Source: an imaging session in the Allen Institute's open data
# When the picture stays the same, upper-layer interneurons of visual cortex switch on

A neuron shown an unchanging picture is expected to adapt and grow quiet. In the primary visual cortex of this mouse, nearly a third of the inhibitory neurons did the reverse. They stayed low for the first ten seconds of a stationary grating, then climbed together to more than three times their earlier signal, and sank again when the grating changed. Most lay near the top of the cortex. Deeper interneurons answered the change itself, and a handful moved in close opposition to the climbing group.

This slow behaviour could be seen because, early in training, the picture never leaves the screen and sometimes stands for most of a minute. Interneurons also kept a lasting map that separated two gratings of the same orientation, and four in five of them dropped their activity when the mouse stopped to drink.

## The circuit and the experiment

Other work divides cortical interneurons into a few families. Parvalbumin (PV) cells inhibit the cell bodies of excitatory neurons, and somatostatin (SST) cells inhibit their dendrites. Cells making vasoactive intestinal peptide (VIP), concentrated in the upper layers, mainly inhibit SST cells and are inhibited in return. Neurogliaform cells spread slow inhibition through layer 1. More activity in an interneuron can therefore mean more or less inhibition of the cortex, depending on its family.

Here all the families carried the calcium indicator jGCaMP8s, so every family name given to a cell below is a guess. The recording, from one female mouse in the Allen Institute's open data, followed 381 distinct interneurons in a column 400 µm wide, at eight depths from 42 to 312 µm, about 11 times a second. Activity is given as ΔF/F, the percentage by which a cell's fluorescence exceeds its baseline.

The head-fixed mouse ran on a disc, facing a grating that now and then turned by 90°. A lick within a second of the turn earned water. Touching the spout too early postponed the next change, so the waits varied. The 262 changes were typically 11 s apart, but 42 waits passed 20 s and the longest lasted 54 s. I call the time since the last change the grating's age. On 46 sham trials the moment for a change arrived and the picture stayed the same. The mouse ran for 73% of the hour and worked for water only in the first 20 minutes. No pupil or eye measurements were available.

Two standard results held. The change excited 59% of the interneurons and inhibited 9%, with the population signal rising within a tenth of a second and peaking at about 0.2 s. Activity rose with running in 74% of cells and fell in 4%, in line with other work (Pakan et al., 2016, eLife).

## 1. A large group of interneurons climbs after ten seconds of sameness

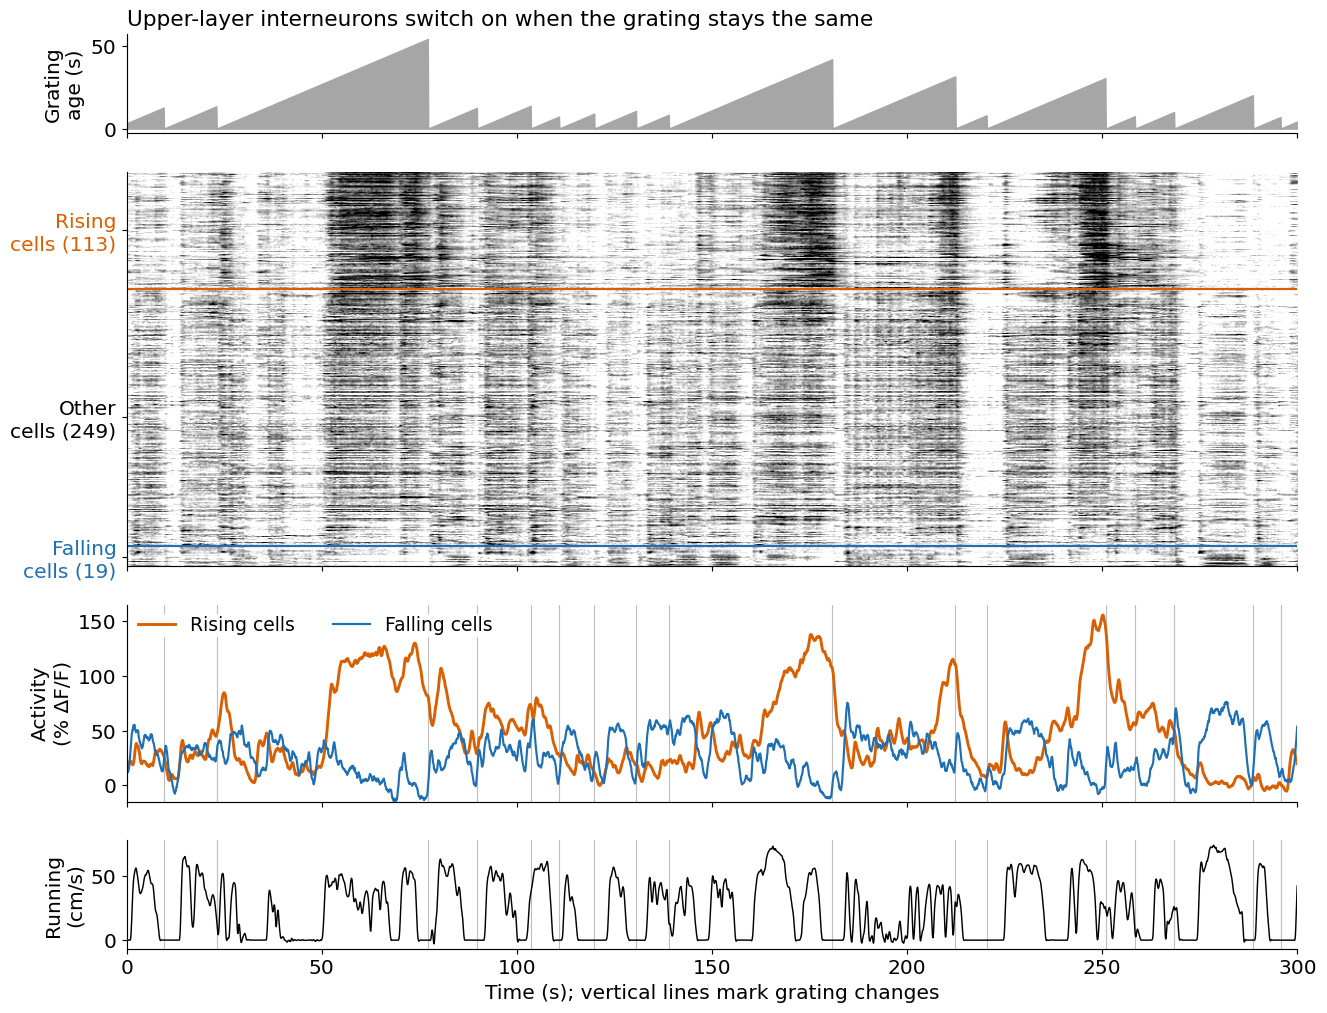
The figure shows five late minutes, chosen for their long waits. Each tooth at the top is one grating growing older, and each row beneath is one cell, dark when active. The upper block of cells lights up in the four longest waits and is much weaker in the many running bouts between them.

Over the whole hour, 227 cells (60%) became more active with grating age, beyond what running, licking, reward or slow drift could explain. Chance would give fewer than one. In 113 cells (30%), the top of a continuum, age uniquely predicted more than 5% of the variance in held-out data. These are the rising cells.

They averaged 21% ΔF/F when the grating was 4–8 s old, still 20% at 8–10 s, then 33% at 12–15 s and 73% at 20–30 s. Cells picked on half the waits climbed nearly as far in the other half. The signal belonged to the cell bodies, whose uncorrected fluorescence grew by 20% while the surrounding mesh of fibres, the neuropil, brightened by only 4%.

The group was a poor clock. It climbed through 60% ΔF/F in 33 of the 42 long waits, at a median age of 17 s, but the middle half of those crossings spread from 12 to 21 s. In the figure's first long wait, the cells stay low while the mouse stands touching the spout and leap up when it sets off. Age seems to make them ready, and the animal's state helps decide the moment.

Slow growth has precedents. VIP and PV cells strengthen over seconds of a drifting grating while most SST cells weaken (Heintz et al., 2022, Nature Communications). In a later stage of this task, VIP cells ramp up between familiar flashed images and ramp further when one is omitted (Garrett et al., 2020, eLife). The ten-second delay may reflect a slowly weakening brake that must fall far enough before the cells escape. But it also matches the typical wait, so the cells might instead signal that a change is overdue.

## 2. The picture governs the climb, and running amplifies it

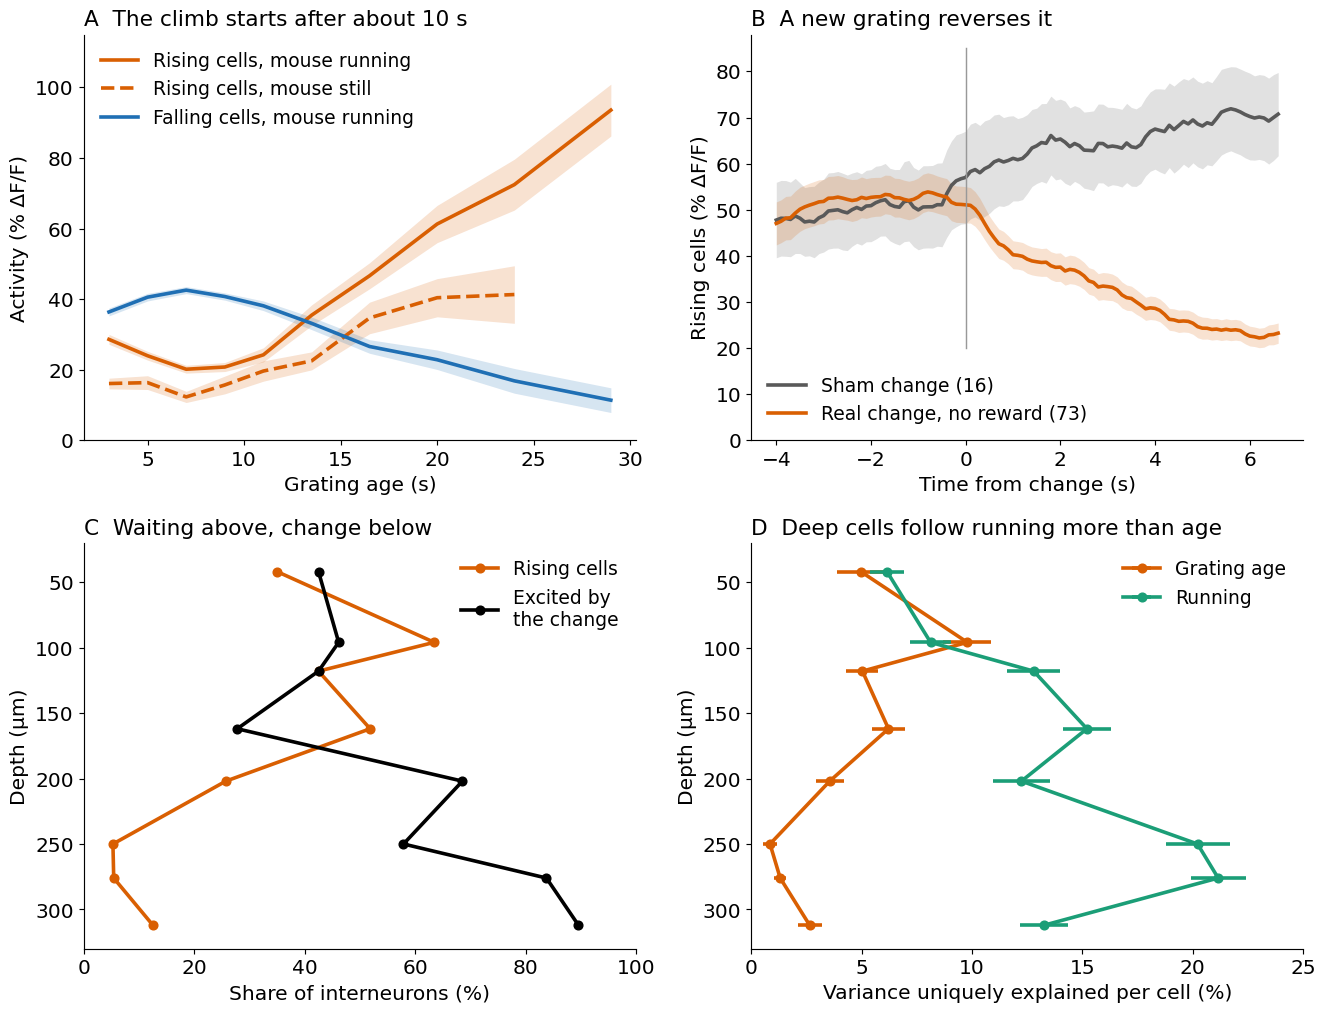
The mouse made its own long waits by touching the spout, so the cells might simply have followed its behaviour. Yet average speed was almost the same under young and old gratings, 31 and 29 cm/s. During running, the rising cells went from 22% to 79% ΔF/F between ages of 4–8 s and 20–30 s. During stillness they went from 14% to 38% (panel A; bands and bars show standard errors).

They climbed just as clearly when the spout had been untouched for three seconds, and when a running bout had only just begun. They climbed under all four gratings, both while the mouse worked (23% to 65%) and after it quit (20% to 76%). Behaviour, drift, grating identity and the brief change response together predicted 24% of the group's variance in held-out data. Adding grating age raised that to 45%.

Sham trials give the cleanest test, because the mouse had to leave the spout alone before shams and real changes alike (panel B). With gratings older than 12 s, the cells stood at 53% before 73 unrewarded changes, nearly all after the mouse quit, and had fallen to 27% three to six seconds later. Across 16 shams they went on rising, from 52% to 68%. A new picture was thus enough to reverse the climb, without water. The reversal was slow, half complete in about 2 s. After rewarded changes the cells fell faster but rebounded, ending at 40% from a start of 48%.

The picture could act through adaptation within the visual pathway, or through a slow shift in arousal or expectation, which running captures only in part. The state did not blind the animal: while working, it caught 10 of 11 changes that followed waits over 18 s, about 60 ms more slowly than after short waits.

## 3. Waiting and change recruit different depths

Rising cells made up 53% of the interneurons at 96–162 µm, in upper layer 2/3, and 35% of those in layer 1. At 250–312 µm, approaching layer 4, they made up only 8% (panel C). The fast response ran the other way. The change excited 79% of these deep cells, 38% of those in upper layer 2/3, and only a quarter of the rising cells.

The deep cells were not simply harder to see, since their activity was the more predictable. Running uniquely explained 19% of their variance and grating age under 2%, against 12% and 7% in upper layer 2/3 (panel D). Nearly half of them did rise with age, but most only weakly.

The likely cause is the changing mix of families with depth. PV and SST cells become commoner towards layer 4, where visual input arrives, while VIP and neurogliaform cells are concentrated above. A high position, a weak response to a new grating and amplification by running all fit VIP cells. The 14 rising cells in layer 1 hint that more than one family takes part.

## 4. The rising cells fluctuate together, and a few cells oppose them

Even after the effects of stimulus and behaviour were set aside, pairs of rising cells fluctuated together with a correlation of 0.40, against 0.12 among the other cells. Distance hardly mattered: the value was 0.42 for cells within 100 µm of each other across the cortex and 0.37 for cells more than 300 µm apart. Whatever drives them reaches the whole column.

Nineteen cells (5%) lost activity as the grating aged, from 37% to 14% ΔF/F. Seventeen of these falling cells were excited by the change, and 11 lay at 250 µm or deeper. Their unexplained fluctuations mirrored those of the rising group, with a correlation of −0.54, whereas the remaining interneurons followed that group at +0.63. The opposition was already present in the first ten seconds of a grating, and was stronger during running (−0.63) than rest (−0.25). Neither side measurably led the other.

Much of this depends on subtracting the neuropil glow, which moves with the rising cells. Without subtraction only about five cells clearly fall with age, and the falling group as a whole shows no correlation. Three widely separated cells, at 162, 202 and 312 µm, are beyond that doubt. Their uncorrected fluorescence opposed the rising group at −0.51 to −0.59, while the tissue around them followed it at +0.42 to +0.51. During running, each lost two thirds or more of its ΔF/F as the grating aged.

VIP and SST cells are known to prefer opposite conditions, with SST cells favouring high contrast and VIP cells low contrast (Millman et al., 2020, eLife). My guess is that the falling cells are SST cells. As they adapt, VIP cells escape and suppress them further, until a fresh grating tips the balance back. A shared input with opposite effects on the two groups would look the same.

On this reading, an old grating comes to resemble a blank screen. Two brief, presumably blank periods lend little support. After the task the rising cells were high (121% ΔF/F), but a 52 s wait had already brought them to about 100%. Before the task they were low (25%), which suggests that a lack of visual drive is not enough.

## 5. Interneurons hold a lasting map of the stationary pattern

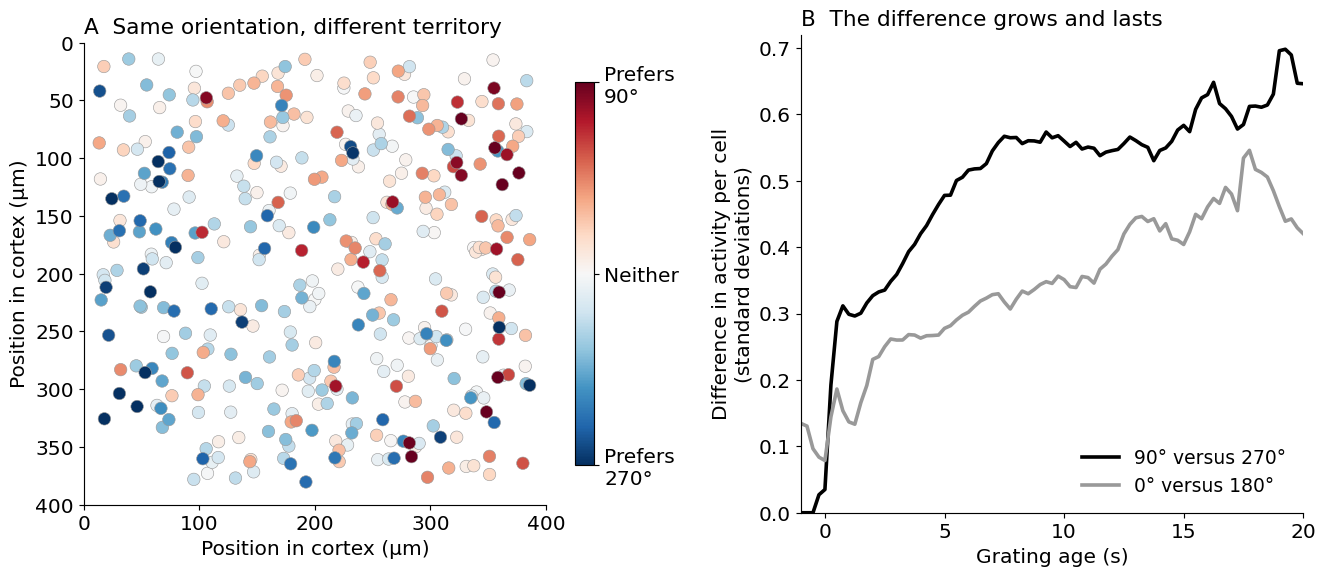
The gratings were set at 0°, 90°, 180° and 270°. A half turn leaves orientation unchanged, so cells that cared only about orientation would see two pictures. These cells saw four. Between 4 and 7 s after the change, 54% of them distinguished 90° from 270°, nearly as many as distinguished the two orientations (58%). Another comparison, 0° against 180°, divided 27%. About one cell would pass by chance.

Preferences for 90° and 270° were laid out across the cortex (panel A, all depths overlaid). In the third of the field at one end, 68 cells preferred 270° and 12 preferred 90°. At the other end the counts were 16 and 46. Preference correlated with position at 0.45, a value no shuffle approached, and it sloped in broadly the same direction at every depth, most weakly in layer 1. Cells kept their preferences from the working period to the idle one (correlation 0.85). The neuropil carried a similar map, but the differences in selective cell bodies were five times larger. The 0° and 180° pair produced no such gradient.

The difference between 90° and 270° almost doubled from the first second to the eighth, then held (panel B). The population identified which of the four gratings was showing on 90% of held-out trials in the first half second, and on 97% after five seconds. Blind guessing gives 25%, but each grating gives away the next one's orientation, so the cells scored 50% even before the change. The same activity patterns still identified 39 of 42 gratings at an age of 20 s. The climb therefore cannot mean that the cortex has lost the picture.

A half turn probably moves the light and dark bars to new positions, although the images were not available to confirm this. Neighbouring cells view neighbouring parts of the screen, so interneurons that pool local activity would inherit a coarse imprint of the bars. Patches favouring light or dark, which are known in mouse visual cortex (Tring et al., 2022, Nature Communications), could also contribute. Interneurons are usually described as broadly tuned, but that may leave room for a durable signal about place.

## 6. Most interneurons go quiet while the mouse drinks

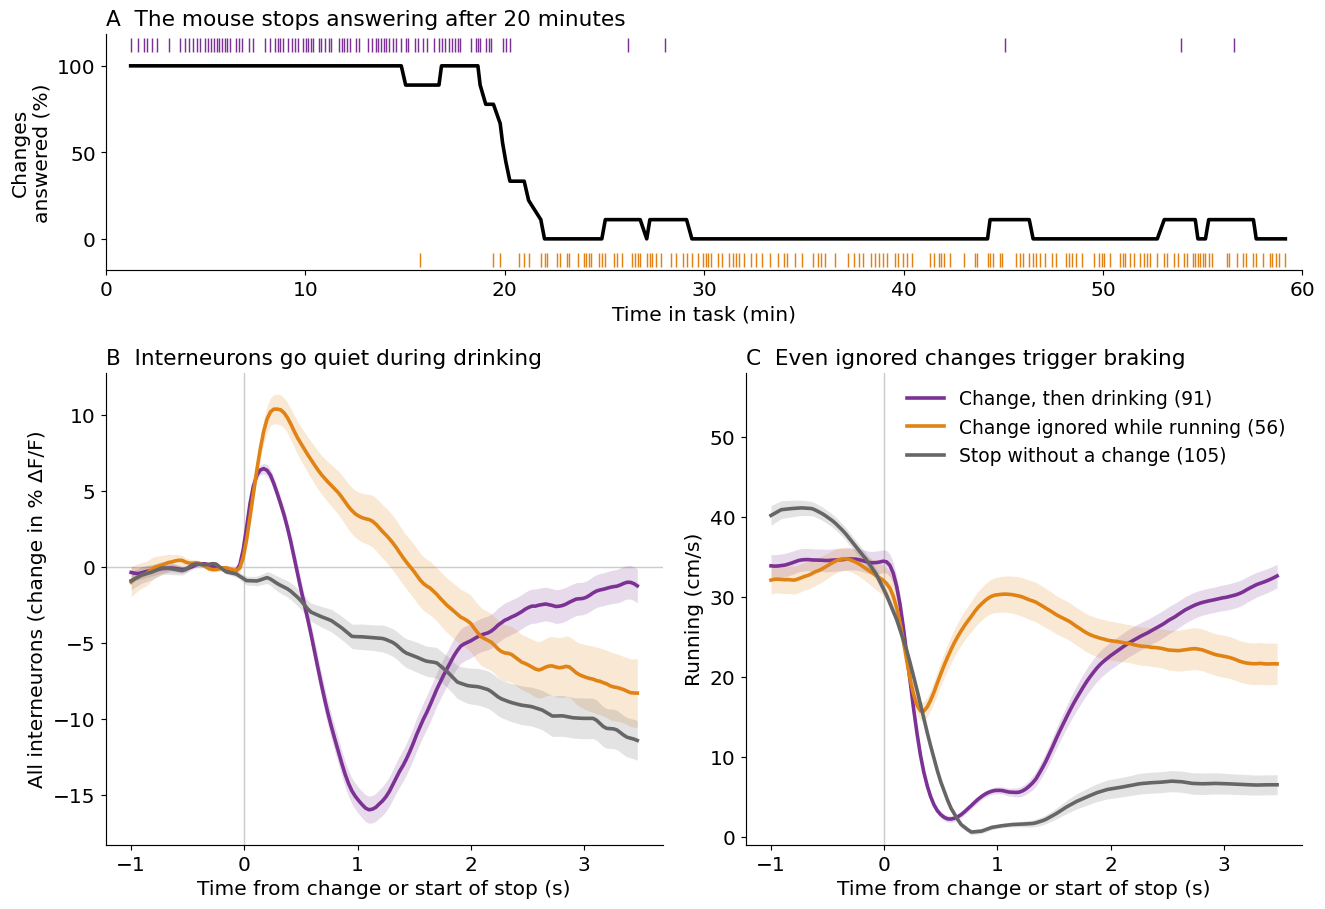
On rewarded trials the mouse braked, licked at 0.4 s, drank for about a second and ran on. The interneurons gave their brief visual response and then dropped (panel B). In all, 309 cells (81%) fell below their level before the change, and only 13 rose. The population went from 24% to 9% ΔF/F, reached its lowest point at 1.1 s, and had largely recovered by 2 s.

Stopping alone lowered activity more slowly. In 105 similar stops without a change, it fell by 5 percentage points over the same interval, against 15 during drinking, and took three seconds to lose 10. In the 16 such stops from the working period the early fall was only 2. Brief unrewarded licks produced almost no dip, and ignored changes during running left activity slightly raised.

The brain probably moved when the mouse braked, but a uniform dimming fits poorly. Relative to control moments, cells that happened to be very active lost about 26 points, while the same cells lost about 4 when they were already quiet. This looks like a real loss of firing.

The dip included 107 of the 113 rising cells, and none of them was excited. That sits awkwardly with calling them VIP cells, because reward activates most VIP cells across the cortex in mice learning an auditory task (Szadai et al., 2022, eLife). Water may have been too predictable here to evoke that response, or the rising cells may belong to another family. The dip itself may reflect a brief withdrawal of excitatory or arousal-related drive during consumption. Reward, sustained licking and any narrowing of the eyes cannot be separated in this session.

## 7. The interneurons keep reporting changes after the mouse quits

For 20 minutes the mouse was nearly perfect, answering 91 of 94 scored changes and only 1 of 14 shams. Then, having earned about 0.9 mL of water, it stopped within a couple of minutes and answered only 5 of the remaining 151 (panel A). It still triggered the spout sensor, but 93% of those contacts came during fast running, against 4% earlier, so many may not have been licks.

The visual response survived. With the mouse running at similar speeds, it was 5.1% ΔF/F at about 0.1 s for both answered and ignored changes. Over the first 0.3 s it was larger for ignored changes, 7.9% against 5.7%, and much the same cells carried it (correlation 0.84). Ignored changes that found the mouse standing still evoked only 3.0%. Since the mouse was often still late in the session, running could easily be mistaken here for an effect of attention.

The animal also went on noticing. Ignored changes slowed it from 34 to 19 cm/s within about half a second (panel C), whereas late shams slowed it only from 38 to 33 cm/s. Yet it left 9 of 12 free drops of water untouched for at least two seconds. The failure to lick therefore probably arose beyond this circuit, in a loss of thirst or motivation. Working and quitting each happened once, so their effects cannot be separated from the passage of time.

## What this adds up to

In this one mouse, inhibitory neurons carried three kinds of information about a motionless picture. A fast response, strongest in deeper cells, marked that it had changed. A map spread across the column reported which pattern was present. A slow, coordinated group near the surface reflected how long it had stayed the same. All three persisted whether or not the animal was using the picture to earn water.

The purpose of the slow group is a guess. If its members are VIP cells, they would release the dendrites of excitatory neurons from inhibition when a scene has gone stale, perhaps raising sensitivity to whatever comes next. If they are neurogliaform cells, they would damp those same dendrites. Their molecular identity would help decide between the two.

